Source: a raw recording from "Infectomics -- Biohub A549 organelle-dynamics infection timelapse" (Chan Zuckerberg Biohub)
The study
Live A549 human lung adenocarcinoma cells carrying fluorescent reporters are imaged in 3D over time on Mantis, a combined label-free and light-sheet microscope. With this marker, 45 fields in five wells received dengue virus (MOI 5) and 9 fields in one well were uninfected controls.

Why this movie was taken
It is one field from dengue well B2 in a collection on organelle dynamics during infection; it was not chosen for what it shows. Left panel: fluorescence, green = TOMM20 (mitochondria), magenta = pAL40 (viral infection reporter). The record does not describe the pAL40 design; from general knowledge, flavivirus sensors of this kind are anchored in the endoplasmic reticulum and move into the nucleus once cut by the viral protease. Right panel: label-free phase of the same field, one plane. There are 67 frames, 30 min apart, from 4 h to 37 h after infection (taking the archive's 'hours post perturbation' as the first frame); 0.227 µm per pixel. Fluorescence is a projection that may miss part of the cells' depth, shown at fixed contrast with gamma 0.7; the brightest parts can saturate. Bleaching, drift and focus are not corrected. Virus was added before filming began.

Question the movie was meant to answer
How, if at all, do the infection reporter, the mitochondria and the cells' shape and number change over time after dengue virus is added?

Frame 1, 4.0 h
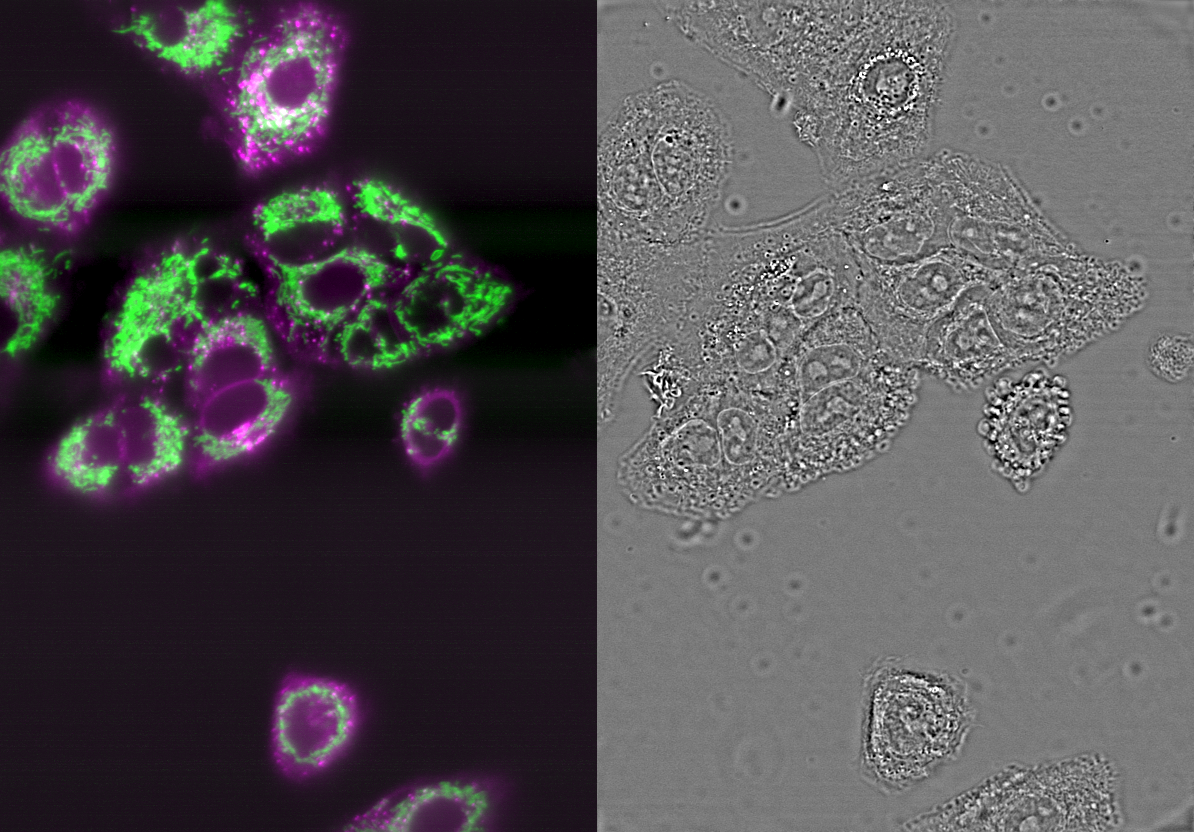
These A549 lung epithelial cells are probably at the entry or early translation stage of dengue infection, with no clear sign yet of reporter activation. Dengue enters by endocytosis, and its RNA is translated at the endoplasmic reticulum (ER), where the viral protease NS2B-NS3 matures the polyprotein. If pAL40 works like similar sensors, that protease would free it from the ER to enter the nucleus.

At 4 h, pAL40 lies mostly in the cytoplasm as haze and puncta and outlines several nuclear envelopes, as expected for an uncut ER-anchored protein. Nuclei are mostly darker than their surroundings; the weak signal over some may be ER above or below them in the projection. Expression varies widely between cells, so brightness alone cannot report infection.

TOMM20, an import receptor on the outer mitochondrial membrane, shows dense networks of threads and short rods hugging the nuclei. In other work, dengue proteins have been reported both to elongate mitochondria and to cleave their fusion proteins, so either change is possible here.

Most cells are flat and attached, many joined in an island, with clear nuclei and nucleoli. One cell beside the island is already contracted and blebbing, probably stressed or dying, too early to blame confidently on viral replication.

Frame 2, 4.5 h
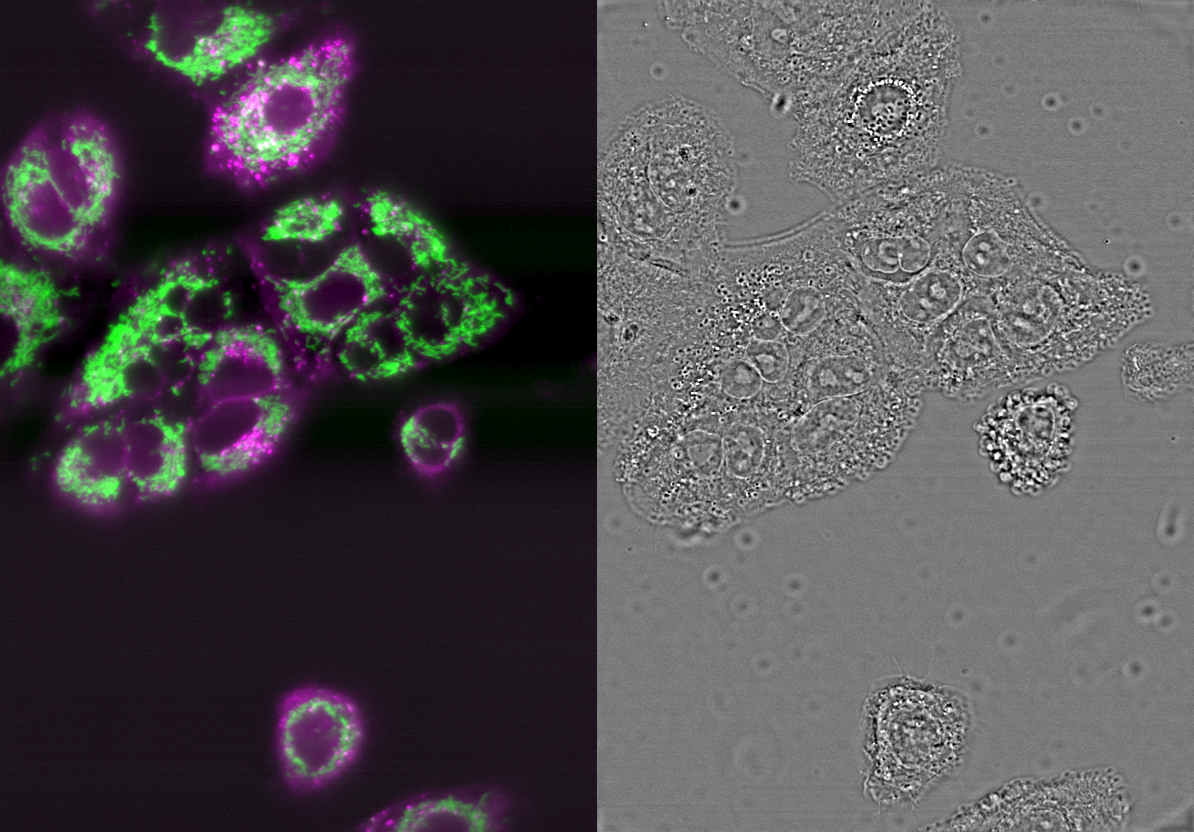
The cells are carrying on with ordinary traffic and crawling, and half an hour has brought no sign that the viral protease is cutting the reporter. pAL40 still fills the cytoplasm and rims nuclei, and nuclear interiors stay dimmer than their surroundings, so any NS2B-NS3 made so far is below what this sensor shows.

In the strongly expressing cell above the island, the pAL40 puncta have scattered and some look rounder and larger. Such round bodies fit lysosomes or reporter aggregates better than ER sheets, so the first note's reading of the puncta as ER-anchored protein was too simple.

TOMM20-labelled mitochondria have rearranged without clearly fragmenting or elongating. A thin mitochondrial strand now runs between the two closely apposed left-hand nuclei; it could lie inside one binucleate cell or mark where two cells touch. The contracted cell keeps blebbing but remains attached, so its actomyosin cortex is probably still active and its death is not established.

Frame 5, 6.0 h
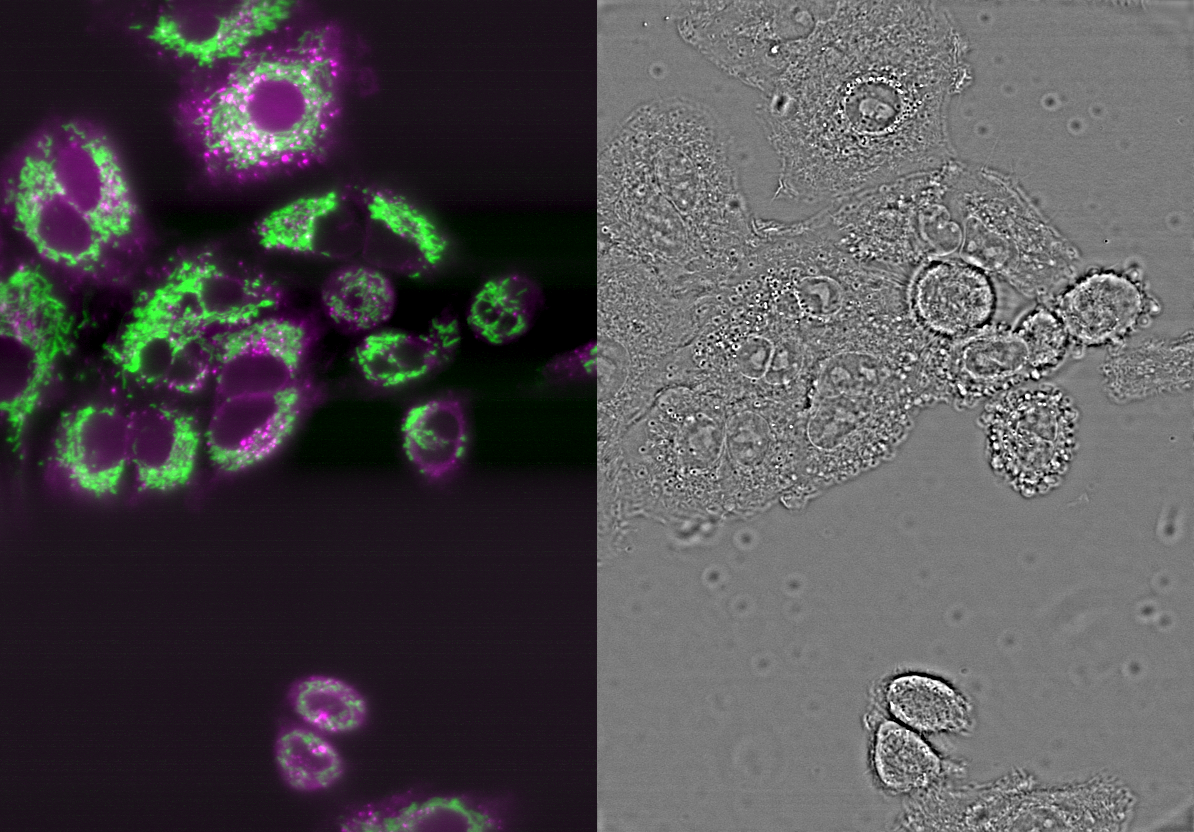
Several cells are still cycling, and two may be starting to move pAL40 into their nuclei. The lone cell below the island rounded up, then split into two daughters of similar size. Both inherited TOMM20-labelled mitochondria and pAL40, so this cell completed division despite virus exposure. An island cell has also become a smooth sphere with mitochondria dispersed around a dark centre, probably entering mitosis.

A second division is under way at the island's right edge. A cell there rounded by 5.5 h on retraction fibres, its mitochondria pushed aside from a dense central plate that fits metaphase chromosomes. By 6.0 h it has split unequally into a large blebbing sphere at the island's tip and a smaller one against its neighbour. Blebbing of this kind is common as cells finish dividing, so it need not be stress.

In the strongly expressing cell above the island and the upper of the two left-hand nuclei, nuclear pAL40 is rising, though in the first it is still a little below its surroundings. Early NS2B-NS3 cleavage could explain this, but so could leakage or a changed imaging depth; a sustained rise would favour cleavage. Mitochondria in the flat cells remain networked, with no clear infection-related change.

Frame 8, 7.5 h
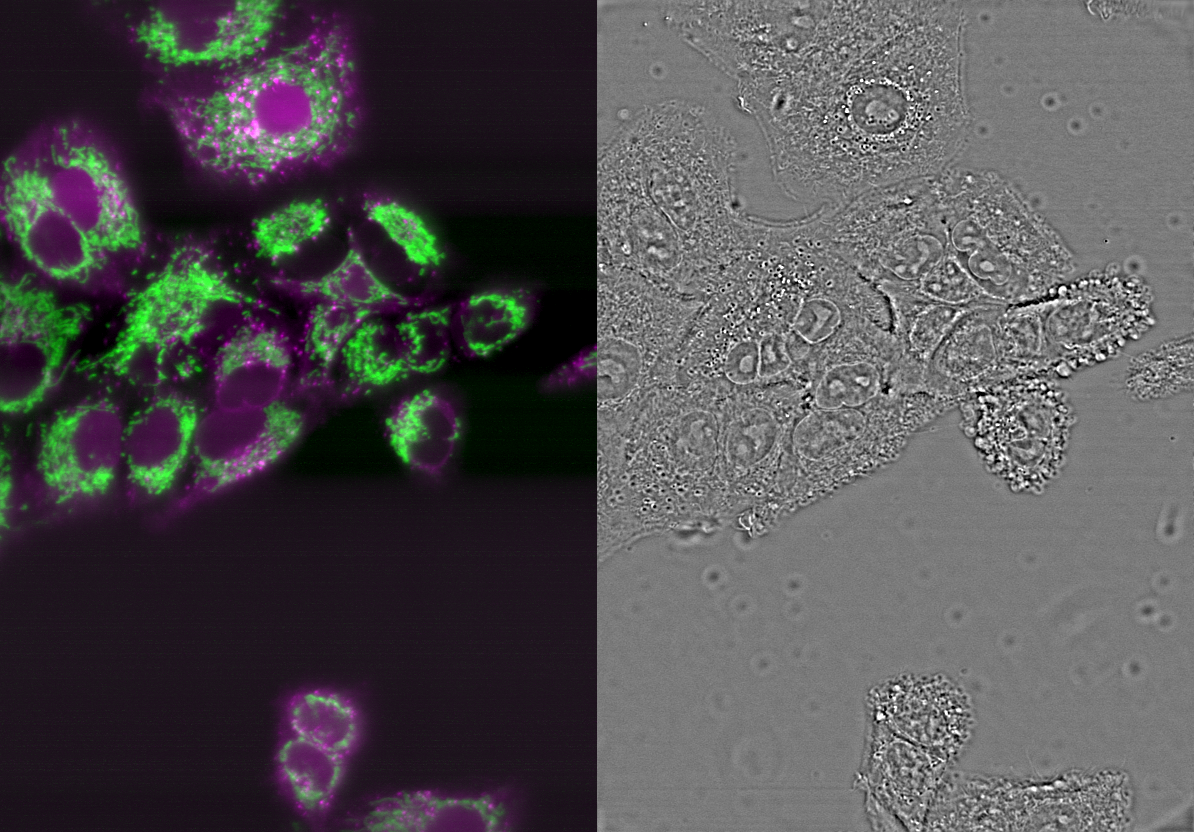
The island is still proliferating. The smooth sphere was indeed in mitosis: by 6.5 h it had given two daughters, each with TOMM20-labelled mitochondria, and within an hour they flattened and wedged between their neighbours, one triangular and one narrow. The lone cell's daughters have also flattened, so mitotic exit and re-adhesion remain intact this early after virus exposure. The unequal daughters at the island's right edge have re-spread with their neighbour into a joined row of three. Blebbing persists on the outermost daughter and in the contracted cell below.

In the strongly expressing cell, pAL40 changes place: the nucleus has brightened by about a third since 6.0 h and, from 7.0 h, outshines its own cytoplasm, which is dimming. Nuclei in uninfected fields stay darker than their cytoplasm at this age, so protease cleavage now explains the shift better than leakage or a focus change. In new daughters, reporter could also enter when the nuclear envelope opens at mitosis. The strongly expressing cell has spread toward its left-hand neighbour, and its mitochondria now reach outward as threads, probably along microtubules; this need not be virus-driven elongation.

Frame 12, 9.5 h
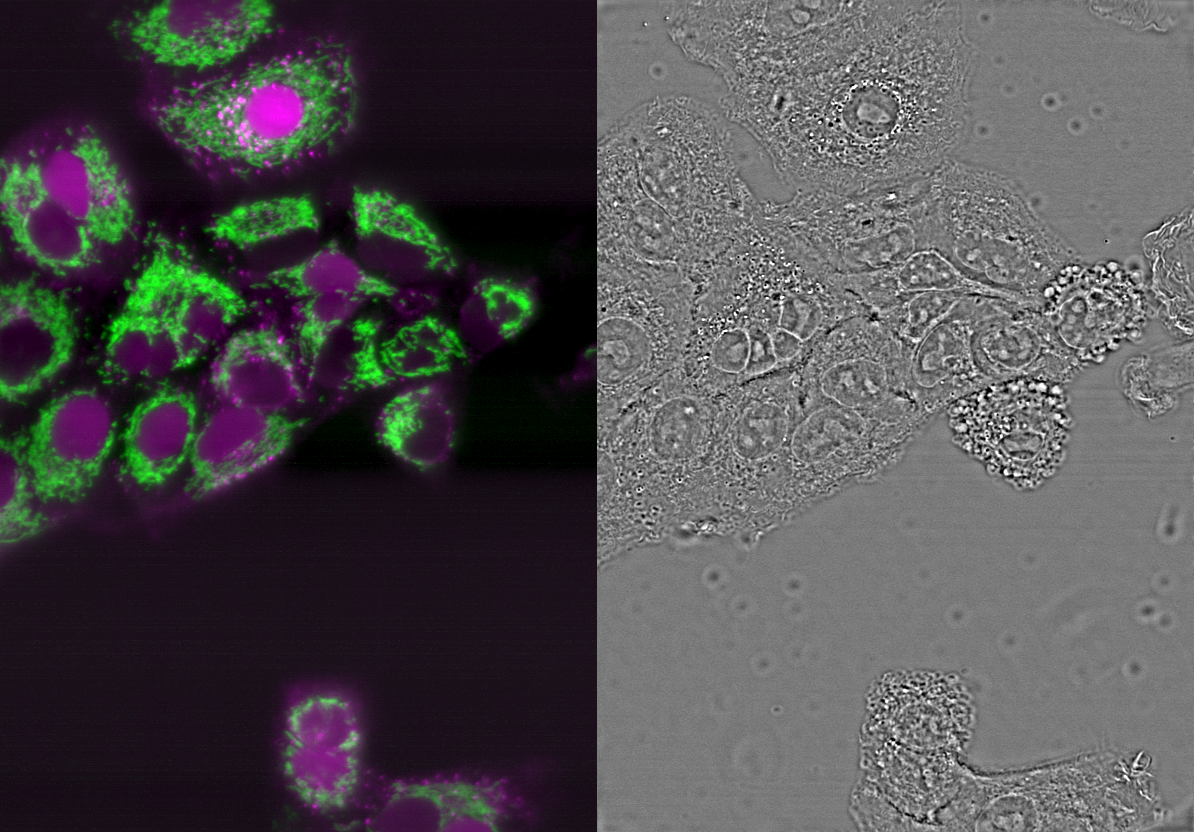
Nuclear pAL40 is now rising in several cells, probably because NS2B-NS3 is cutting more reporter as viral translation proceeds. In the strongly expressing cell, the nucleus brightens step by step until it is the brightest structure in the field, while cytoplasmic puncta persist. Nuclei along the island's lower row, the lobes of the large multinucleate cell and the small triangular daughter at the island's centre also fill, more weakly. The two upper island cells keep dark nuclei, so a field-wide imaging change is unlikely; they may be uninfected, delayed or low expressers.

Uninfected cells imaged the same way still hold pAL40 outside their nuclei at this age, which makes slow leakage a poor explanation. The timing also suits infection: a similar ER-anchored sensor began entering nuclei at about 8 h after dengue was added, and did not enter them in uninfected cells (PMC9640912).

In the left-hand pair, only the upper nucleus clearly brightens, to more than twice the lower. Nuclei sharing one cytoplasm should import similarly, so these are probably two overlapping cells.

Mitochondria remain networked even in the strongest responder, so reporter entry precedes any obvious TOMM20 change. Both blebbing cells stay attached and have not clearly died.

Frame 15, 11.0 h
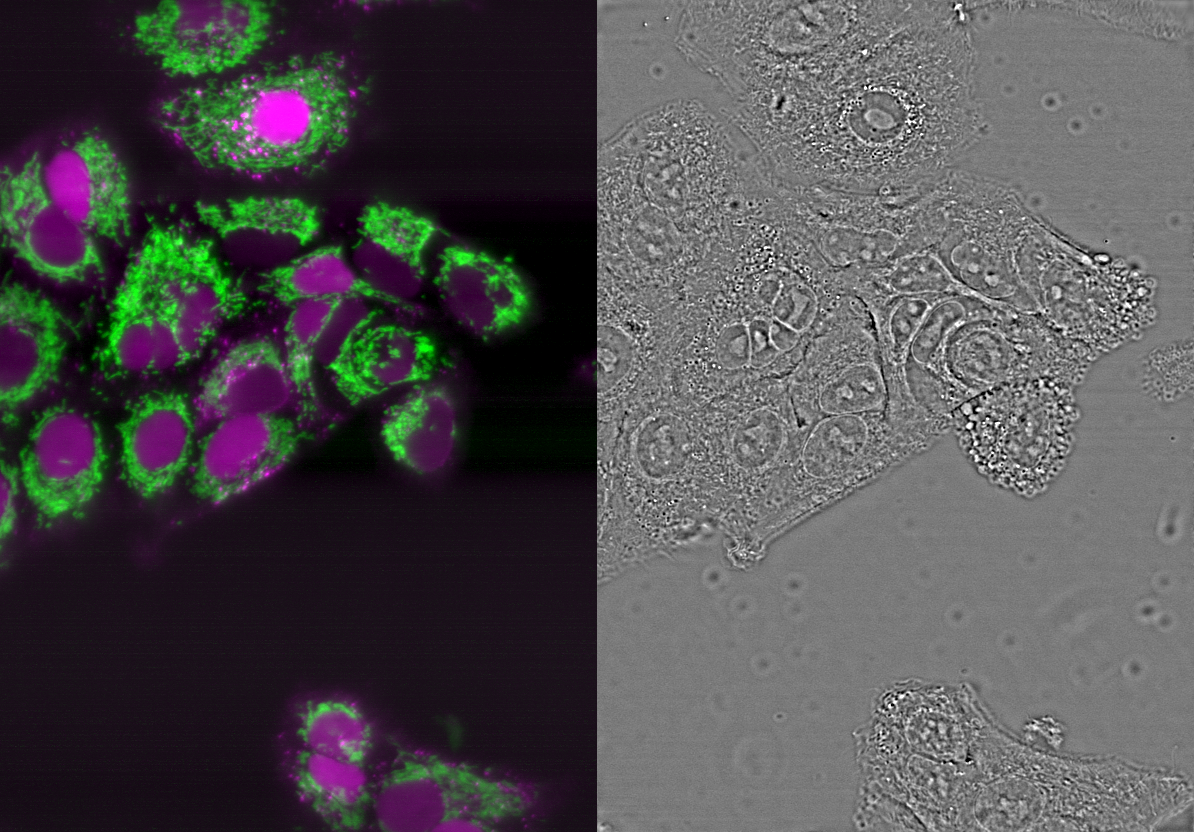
Probable protease activation is spreading unevenly, with cells crossing into visible nuclear reporter at different times. In the left-hand pair, pAL40 climbs steadily in the upper nucleus while the touching lower one only begins to rise, which strengthens the case for two overlapping cells. The small triangular cell's nucleus also brightens, and its narrow sister just below begins to follow. The upper-right island cell's nucleus now stands weakly out from its cytoplasm, and its upper neighbour's has risen to about the level of its surroundings. This spread could reflect virus dose, replication onset or how much reporter each cell holds; leakage is unlikely, since uninfected nuclei stay dark at the same age. The strongest responder's nucleus is saturated, so any further rise there is hidden.

The blebbing daughter at the island's outer tip re-spreads: its blebs retreat to the free edge and its mitochondria open from a compact ring into a wider network. Its contraction was therefore a slow recovery from division, not death. The blebbing cell below it stays contracted. The lone cell's daughters flatten again, both with pAL40-filled nuclei.

Even in activated cells, mitochondria remain networked without consistent fragmentation or elongation.

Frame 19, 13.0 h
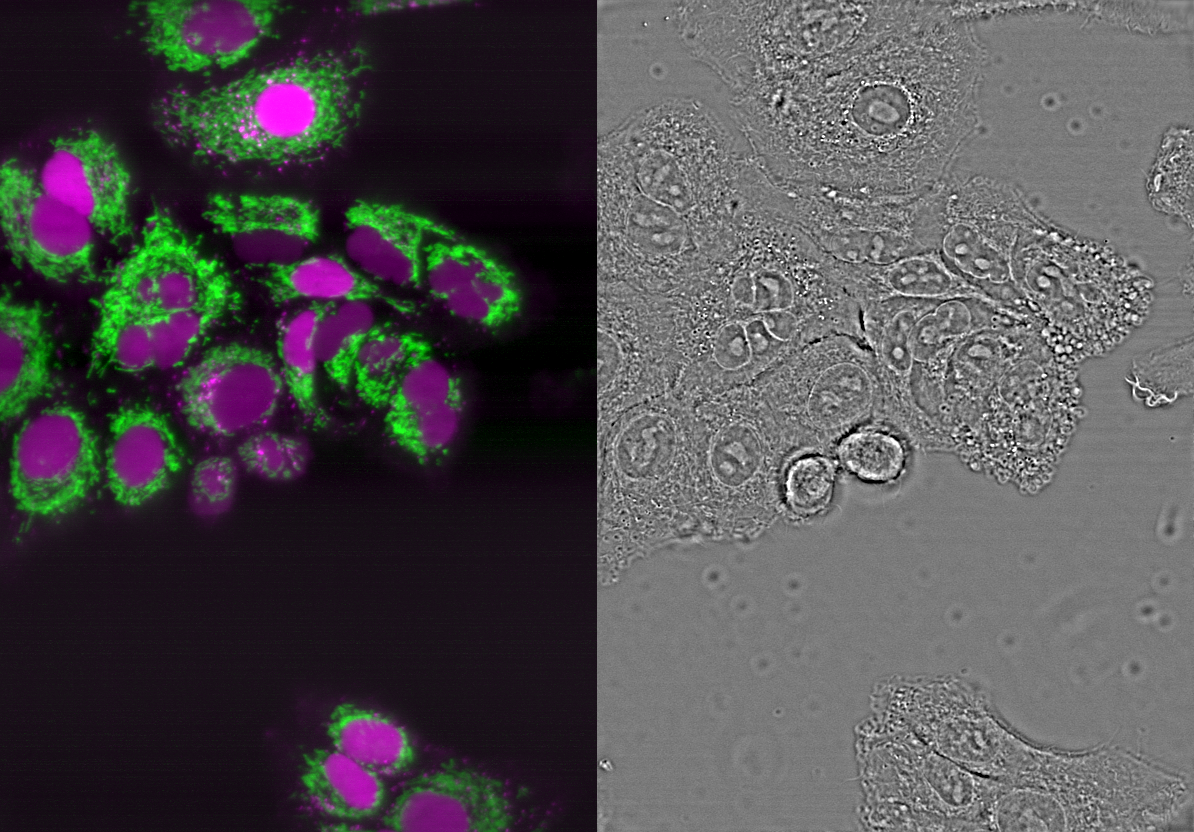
A cell with reporter-filled nucleus can still divide, so whatever drives pAL40 into nuclei has not yet blocked the cell cycle. The lower-row cell nearest the free edge held strong nuclear pAL40 at 12.0 h, rounded by 12.5 h as that signal dispersed through the cell, and had two round daughters by 13.0 h. The dispersal fits nuclear envelope breakdown and suggests that much of the nuclear pAL40 is soluble rather than chromatin-bound. Its mitochondria became scattered short pieces, probably through mitotic fission rather than viral damage, since non-mitotic neighbours keep networks.

Nuclear entry has now reached almost every cell in view. pAL40 keeps rising in the small triangular cell, its narrow sister and both left-hand nuclei. The upper island cells follow: the upper one's nucleus is dim in absolute terms but now brighter than its own cytoplasm, which makes it a low expresser rather than an uninfected cell. The ratio of nucleus to cytoplasm, not brightness, is therefore the better sign of activation.

The lower blebbing cell, still contracted at 11.0 h, gradually spreads against its neighbours while blebs persist at its free margin. Its nuclear reporter also brightens, so the early suspicion of death now looks wrong.

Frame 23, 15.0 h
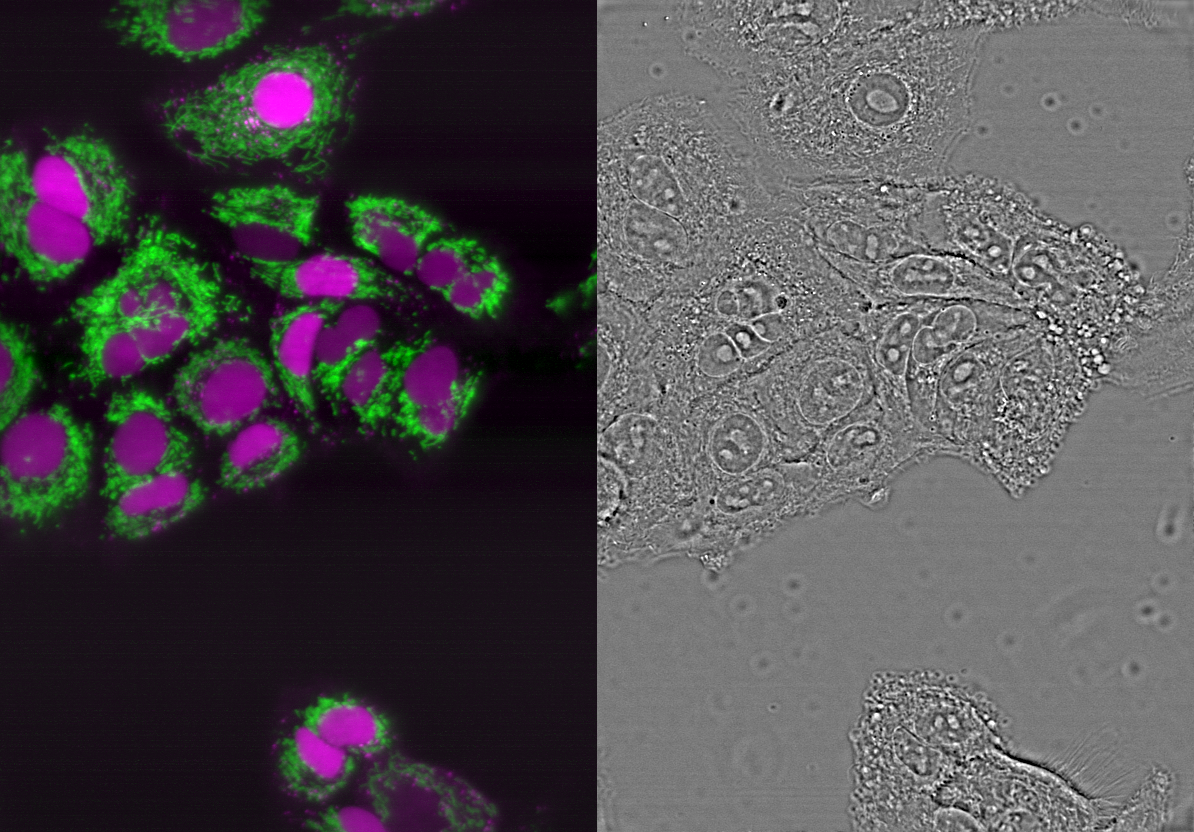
The new daughters return the reporter to their nuclei quickly. By 13.5 h they are re-spreading with pAL40 already concentrated over their nuclei, and by 15.0 h they lie flat in the island's edge with TOMM20-labelled networks around each nucleus. Refilling within one frame of being round fits import of soluble, probably already cleaved reporter into re-forming nuclei, so their nuclear signal need not mean new cleavage. Their mitochondrial recovery supports mitotic fission over viral damage.

The left pair's lower nucleus keeps rising toward its partner, so its cell probably started later. The upper island nuclei are weaker but clearly filled; their dimness probably reflects how little reporter these cells carry rather than a lack of protease.

In the strongest responder, cytoplasmic puncta thin out and mitochondria look more threadlike. This may be early elongation, but a depth change or less masking by puncta could look similar.

In the lower group, a flat cell contracts by 15.0 h, leaving retraction fibres as nuclear pAL40 becomes diffuse. It is probably entering mitosis, though stress is possible. At the island's right edge, blebs fade on the lower cell but persist at the outer tip.

